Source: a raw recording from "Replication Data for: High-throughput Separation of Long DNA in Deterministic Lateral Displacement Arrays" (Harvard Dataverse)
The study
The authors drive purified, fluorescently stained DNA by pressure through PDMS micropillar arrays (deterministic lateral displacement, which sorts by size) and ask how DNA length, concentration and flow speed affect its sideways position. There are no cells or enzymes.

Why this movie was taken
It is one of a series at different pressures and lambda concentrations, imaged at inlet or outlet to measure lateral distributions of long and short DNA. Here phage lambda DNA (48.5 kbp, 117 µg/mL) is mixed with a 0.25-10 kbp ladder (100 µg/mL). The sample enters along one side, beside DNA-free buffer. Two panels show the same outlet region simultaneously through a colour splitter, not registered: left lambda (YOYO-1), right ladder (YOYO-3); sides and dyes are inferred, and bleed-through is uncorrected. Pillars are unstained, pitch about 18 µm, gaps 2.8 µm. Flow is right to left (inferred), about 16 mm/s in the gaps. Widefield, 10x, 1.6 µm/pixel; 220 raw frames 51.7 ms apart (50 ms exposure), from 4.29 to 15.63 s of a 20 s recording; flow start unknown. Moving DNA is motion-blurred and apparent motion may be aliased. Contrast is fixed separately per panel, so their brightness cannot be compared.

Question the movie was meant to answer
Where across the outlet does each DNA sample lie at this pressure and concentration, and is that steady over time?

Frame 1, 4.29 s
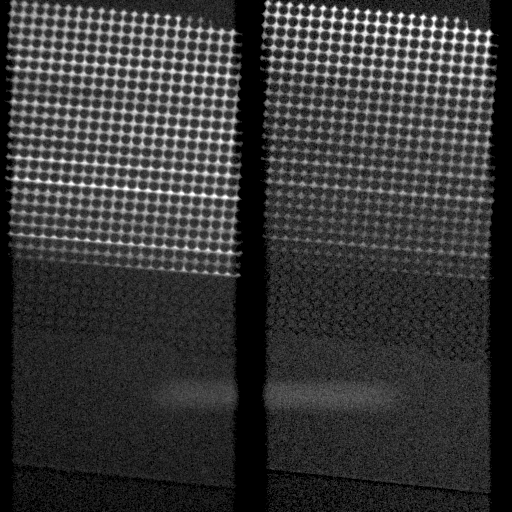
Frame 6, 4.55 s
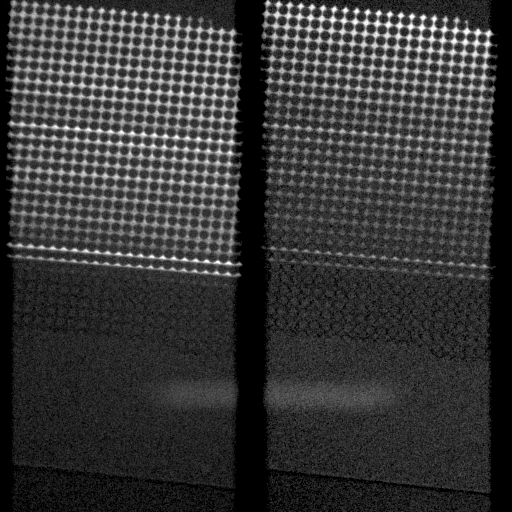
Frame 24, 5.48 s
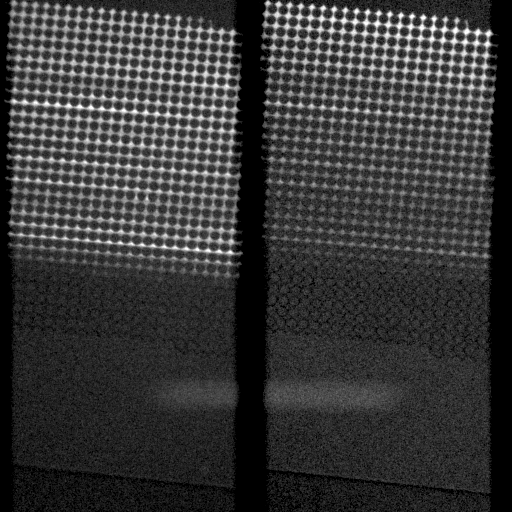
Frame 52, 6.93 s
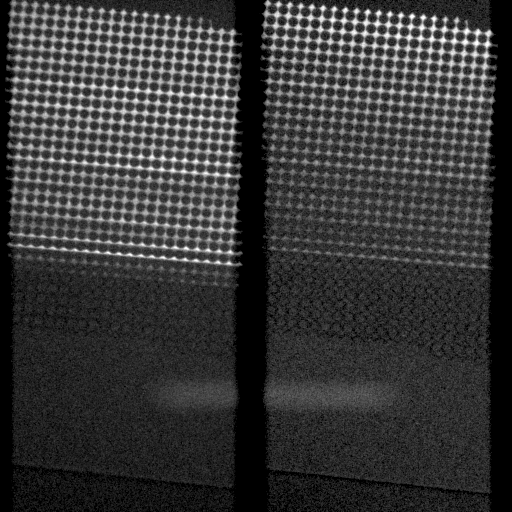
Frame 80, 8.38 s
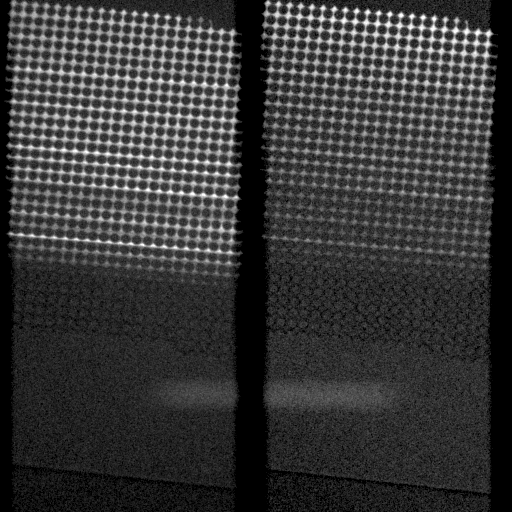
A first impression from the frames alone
Lambda travels in collective, row-locked packets that switch rows independently within 0.05-0.15 s while the mean band stays put. Seen: the same few rows fill and empty repeatedly, and rows are skipped (a depleted row between two lit ones from 9.16 to about 9.4 s, frames 95-100). Separate rows light within one exposure interval (10.35 s, frame 118), and streams commonly last one to three exposures. The notes give total lambda as varying by about 3% over the early part, with no mid-band gain when the outer rows lose. Established: semidilute DNA is viscoelastic and can form fluctuating, unstable flows in pillar arrays. Inference: a packet lasting about one exposure is roughly half a millimetre long at about 10 mm/s, far longer than one stretched lambda, so each packet holds many molecules in succession. The pillar rows may quantise an elastic fluctuation into on/off lane loading. Sorter behaviour is usually reported as time-averaged profiles, which would hide this. Clumped supply or pump noise could mimic part of it.

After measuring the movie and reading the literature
Pumped DNA arrives in lane-by-lane clumps
When DNA is pumped fast through a grid of tiny pillars, it reaches the outlet as clumps a few tenths of a millimetre long that ride down single lanes and are only weakly matched in neighbouring lanes, while the stream as a whole stays in place.

Two limits come first. The cause is untested: no inlet, bead, velocity, lambda-only or ladder-only data were available. And the nearest control is partly against the reading: dilute lambda at 3000 mbar, which still contains 100 µg/mL ladder, also shows lane packets, in 6 of 6 lanes, with CV about a quarter of the main movie's at half-maximum intensity.

What is seen is firm. In lambda DNA at 2000 mbar, lanes between pillar rows brighten and dim: about 10% in the middle of the band, 40% in rows 22-23, 80% in the outermost. Nine in ten bright episodes in the outer six rows last three exposures or fewer, while total lambda varies 3.8% and the band centre 0.28 row. The reader's events at frames 95-100 and 118 are there.

'Switching rows' is not. Hand-over would make neighbours anticorrelate; 0 of 58 pairs do so significantly in the three fast semidilute movies. Nor are lanes independent: neighbours share a little (mean r 0.12-0.22, above chance, 18 of 58 pairs individually significant), and skipped rows are no commoner than chance, even rarer at 1000 mbar. What moves is a packet along a lane: the downstream end repeats the upstream end later in 61 of 61 lanes, at roughly half the stated gap speed. At 500 mbar packets are followed by eye and are about 0.3 mm long.

The same listed sample at 10 mbar is quieter (median CV 0.015) than all 216 overlapping 500 mbar windows of equal transport distance. That favours a flow-driven origin over a lumpy supply, but it is one recording, its outermost row still varies by 13%, and diffusion could smooth lumps.

Could imaging make this? A 50 ms exposure lets DNA cross much of the field at 2000 mbar, so long uniform streaks and high along-lane correlation are partly forced there; at 500 mbar they are not. Averaging five 500 mbar frames lowers CV slightly and leaves neighbour coupling weak (0.28). Widefield depth projection and scattered light could raise neighbour correlation, not lower it. The excerpt is continuous; longer rhythms cannot be judged.

Ladder brightness follows lambda by nearly the same fraction in 56 of 61 rows, consistent with the authors' idea that lambda carries short DNA, or with dye exchange.

The source already reports such concentration variations in T4, about 0.5 mm long, and attributes them to entanglement and viscoelasticity. Later work describes device-wide waves in dense arrays and flow-direction coupling in sparse ones. What is left is the lane-resolved measurement in lambda/ladder: a new case of a known kind.

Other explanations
1. Clumped or poorly mixed supply: also carried along lanes, and would explain the dilute movie. Against: 10 mbar, same listed sample, is steadier than 216/216 matched 500 mbar windows. But slow transit gives diffusion time to smooth lumps, and there is no inlet movie. 0.25.
2. Pressure or lamp noise as main cause: would move rows together. Lamp CV 0.8%; PC1 10% (main), 14.7% (500), 10% (1000), each just above its null 95% (8.5, 12.8, 9.8%). A small shared part exists; as main cause under 0.05.
3. Sideways wobble of the whole stream: needs a gradient and correlated edge rows. Flat rows 8-13 vary by about 10%; outermost neighbours correlate 0.01-0.15 in main, though one pair (20-21) reaches 0.53. At 500 and 1000 mbar 'skipped rows' are fewer than chance or at its edge (5 v 15.4, range 4-30; 6 v 15.5, range 8-25), so some laterally shared change exists. 0.1.
4. Counting noise: my estimate (assumed depth about 10 µm) gives tens of thousands of molecules per packet, so under 1-2% in filled rows. Rejected for main; may contribute at the dilute edge.
5. Exchange between adjacent rows: predicts negative correlation; 0/58 pairs. Under 0.05 in this field; possible upstream.
6. Imaging: see full report. Binning 500 mbar data 5x does not create or hide the effect.

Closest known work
Nearest: PMC9611613 (source; text read): same device and dataset, concentration variations about 0.5 mm long, speed-dependent, in T4; described as an undulating, pulsing stream. The phenomenon and its proposed cause are theirs. Left as new: its lane-by-lane measurement in lambda/ladder, packet speed, and weak coupling between lanes one pitch apart.
PMC10893274 (opened in part): 400 µg/mL lambda; DNA blobs accumulate and are shed; laterally coordinated waves in dense ordered arrays, coupling only along the flow in a sparse array (100 µm spacing). Differs: here a dense DLD array shows only weak lateral coupling, at lower DNA concentration with side-by-side buffer.
PMC10603618 (opened in part): device-scale waves with triangular pillars, suppressed by alternating pillar orientation. No lane statistics in the passages read.
PMC5827740 (search only): particles in viscoelastic fluid in DLD; critical size, not instability.
The earlier wave report cited in the later papers (ref. 11 / ref. 19) was not found in PMC and not read.

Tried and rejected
- Full independence of lanes: rejected. Mean neighbour r exceeds the null in all three fast semidilute movies and in the dilute one (0.165, null upper limit 0.071).
- Exchange between rows: 0/58 significantly negative pairs in the three semidilute movies, 0/5 in the dilute.
- Skipped rows as a special state: no excess in main (14 v 15.7), deficit at 1000 mbar, near the lower limit at 500.
- Common drive or periodicity: small common part; no sharp peak in the main spectrum.
- Bleed-through as the whole ladder signal: slope varies with row and exceeds the streak ratio, not decisive because of dye exchange.
- Exposure blur: 5-frame binning of the 500 mbar data leaves neighbour r at 0.28 and median CV at 0.137 (unbinned 0.22 and 0.166).
- 10 mbar: median CV 0.012 after detrending, but its outermost row reaches 0.13.
- Packet length at 2000 and 3000 mbar not trusted.

